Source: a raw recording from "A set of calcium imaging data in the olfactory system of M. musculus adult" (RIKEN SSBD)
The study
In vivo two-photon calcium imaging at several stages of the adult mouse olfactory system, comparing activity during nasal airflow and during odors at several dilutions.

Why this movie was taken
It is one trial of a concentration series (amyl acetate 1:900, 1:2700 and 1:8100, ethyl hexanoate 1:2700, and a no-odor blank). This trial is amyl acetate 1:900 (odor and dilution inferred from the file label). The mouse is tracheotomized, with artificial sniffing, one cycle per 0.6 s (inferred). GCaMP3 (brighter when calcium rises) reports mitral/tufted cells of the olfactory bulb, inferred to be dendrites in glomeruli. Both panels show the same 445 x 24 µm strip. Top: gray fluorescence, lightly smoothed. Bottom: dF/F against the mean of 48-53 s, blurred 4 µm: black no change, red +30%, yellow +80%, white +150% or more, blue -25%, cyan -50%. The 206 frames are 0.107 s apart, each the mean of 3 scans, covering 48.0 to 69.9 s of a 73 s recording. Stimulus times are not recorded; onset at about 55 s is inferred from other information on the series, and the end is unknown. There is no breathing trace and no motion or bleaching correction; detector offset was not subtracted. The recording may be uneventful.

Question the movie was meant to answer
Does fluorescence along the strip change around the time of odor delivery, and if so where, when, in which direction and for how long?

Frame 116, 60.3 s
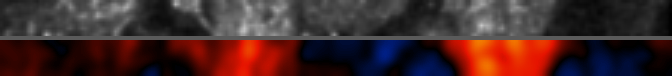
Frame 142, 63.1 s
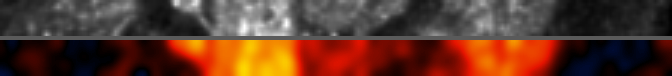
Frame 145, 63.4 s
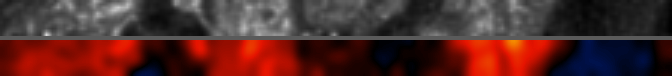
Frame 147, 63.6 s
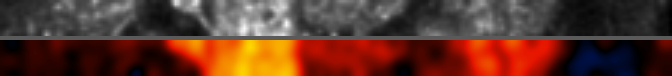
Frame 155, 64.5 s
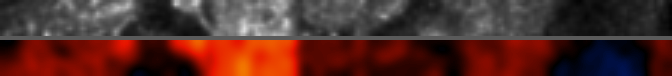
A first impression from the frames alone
Afteractivity without sniff modulation in a glomerulus that had been bursting on every sniff. Seen: during the odor its calcium alternates every 0.6 s between peaks of 120% falling to 66% and deep troughs. After about 61.3 s it holds a nearly steady 32-45% for about 2 s with almost no rhythm, while its neighbours swing strongly. Inference: the notes suggest odor clearance, but odor left in the airstream should still arrive in sniffs, and the indicator had resolved that rhythm moments before. Persistent depolarization of tufted dendrites, glutamate self-excitation, or continuous firing of sensory neurons with odor retained in the mucus would fit better.

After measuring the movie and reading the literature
Smell response outlasts odor, loses sniff rhythm
In one trial in one mouse, a single odor-processing unit of the olfactory bulb that had pulsed with every sniff stayed steadily active for about 1.7 seconds after the odor apparently ended, with most of its sniff rhythm gone; two weaker-odor trials showed only shorter, falling tails.

What is untested comes first: nothing here measures sensory input, airstream odor or valve times, and each dilution has one trial in one mouse. Cause is therefore inference.

What is seen: in the trial labeled amyl acetate 1:900, the second responding glomerulus pulses with every artificial sniff from about 55.2 s. Late in the odor it averages 52% above baseline with a 1.67 Hz amplitude of 0.148. Near 61.5 s the pulsing collapses but the signal does not. For about 1.7 s it stays at 30-43%, amplitude 0.043, then falls. Neighbors keep or strengthen their rhythm, so sniffing went on; image shift and saturation were negligible. A small, later ripple survives, partly shared with surrounding tissue.

The flat plateau occurs in 1 of 3 amyl acetate trials. Loss of relative rhythm after offset occurs in 3 of 3: amplitude over mean goes from 0.21-0.31 to 0.10-0.13. Neither the blank nor ethyl hexanoate shows a comparable tail in this glomerulus.

The indicator alone is not slow enough. The glomerulus lost about 47% within 0.35 s in odor cycles, and another glomerulus decayed with a 0.38 s time constant. Linear deconvolution suggests that drive between sniffs rose after offset at 1:900, but only for decay constants of 0.3 s or more, and not reliably at 1:8100.

Tail length follows labeled concentration: half-fall 2.52, 1.35 and 0.28 s after 61.5 s for 1:900, 1:2700 and 1:8100, in the gray panel and in all three sub-regions. It does not follow response size: peak dF/F was 1.13, 1.30, 1.43, and absolute gray increases rank alike. This favors retained odor or slow receptor shut-off over purely activity-driven self-excitation. Against it, dilution and trial order are fully confounded, baseline fell across trials, low-threshold crossings are not ordered, and spacing is too irregular to claim exponential clearance. Release from inhibition may add, although at 1:8100 neighbors rebound while this glomerulus falls.

Frame averaging cannot remove a 0.6 s rhythm; blur and out-of-focus neuropil can affect the residual ripple.

The source paper was not accessible and may plot these traces. The nearest paper that I opened, PMC8059884, reports slow returns after odor, tonic non-respiratory glutamate signals and tonic components growing with concentration. Two closer-titled papers, on persistent discharge and odor afterimages, could not be opened. What is left as possibly new is the phasic-to-steady change at offset within one glomerulus, seen once as a plateau. It is a clear case of known afteractivity, cause undecided; randomized repeats with axon imaging would separate nose from bulb.

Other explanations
1) Mitral/tufted or glomerular self-excitation (NMDA or mGluR1), about 22%. For: rhythm lost; with linear deconvolution, inter-sniff minima at 1:900 rise after offset from 0.02-0.09 to 0.19-0.26 dF/F units (tau 0.38 s). Against: this rise depends on tau: present at 0.3-0.7 s, absent at 0.2 s, and values above about 0.45 s give impossible negative drive during odor; at 1:8100 it is absent for tau 0.2-0.3 s and at best one cycle at 0.38 s. Tail does not follow preceding response size. Not excluded; slow receptor shut-off could trigger it.
2) Release from inhibition at offset, about 15%. For: M goes -0.02 to +0.09 and G1 and L rise then. Against: these are sniff-locked, and in 1:8100 M rebounds while G2 falls.
3) Trial order (habituation, drifting state) sets tail length, about 8% as main cause of the grading; cannot be separated here. It would not explain the plateau itself.
4) Slow indicator or out-of-focus light, about 5%. For: flank subtraction removes part of the ripple. Against: G2 falls about 47% in 0.35 s in odor cycles; L with ethyl hexanoate decays with 0.38 s; 1:8100 halves 0.28 s after 61.5 s.
5) Motion, saturation, stopped sniffing or a later valve closure at 1:900, under 3%; M rebounds at 61.78 s in both 1:900 and 1:8100.

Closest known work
Nearest opened: PMC8059884 (Moran et al. 2021), passages. Glutamate imaging on mitral/tufted dendrites shows inhalation-linked transients, prolonged increases returning slowly after odor offset, tonic signals without respiratory coupling in awake mice, and a larger tonic component at higher concentration in some glomeruli. Left as new: one glomerulus changing from phasic to nearly steady calcium at odor offset, in one trial, with graded shorter tails in two more.
PMC3761593 (Patterson et al. 2013), tried and not open: its title, seen in reference lists, says odor representations persist as an afterimage. Sniff modulation could not be checked.
Matsumoto et al. 2009, no PMC id found and not opened; reference in PMC8059884: odor-induced persistent discharge of mitral cells in the mouse. It may already contain this result; sniff locking and dilution could not be checked.
PMC8578712, passages opened: receptor block removes inhalation-linked transients in most glomeruli and leaves a weak tonic signal, possibly metabotropic. Different: during odor, under drugs.
PMC12044044, passages opened: brief superficial tufted activation gives NMDA-dependent mitral bursts of about 1.5 s. Different: optogenetic.
PMC5960692, abstract opening only: odor-specific post-stimulus responses in flies. Different organism.

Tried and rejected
Opposite-phase cancellation inside G2 (coherence 0.98). Lateral motion. Saturation. Loss of sniffing. Indicator decay alone. Later valve closure. Preceding response size as cause of the longer tail. Exponential clearance as an established law: withdrawn to a possibility because spacing depends on threshold and time reference. Rise in inter-sniff drive as a general finding: narrowed to 1:900 and to tau of 0.3 s or more. A single exponential from offset in 1:900 fits badly (6.7 s with a floor of -0.24).
Projection and averaging: each frame averages 3 scans (0.107 s), too short to erase a 0.6 s rhythm that is seen seconds earlier and in neighbors at the same frames. The 4 µm blur and single optical strip could mix neuropil into G2, and whole-patch means hide single dendrites. The excerpt ends at 69.9 s, after the tail. The columns 415-460 patch with ethyl hexanoate drops from amplitude 0.106 to 0.028 and mean 0.33 to 0.15, but lies among rebounding tissue and was not counted.

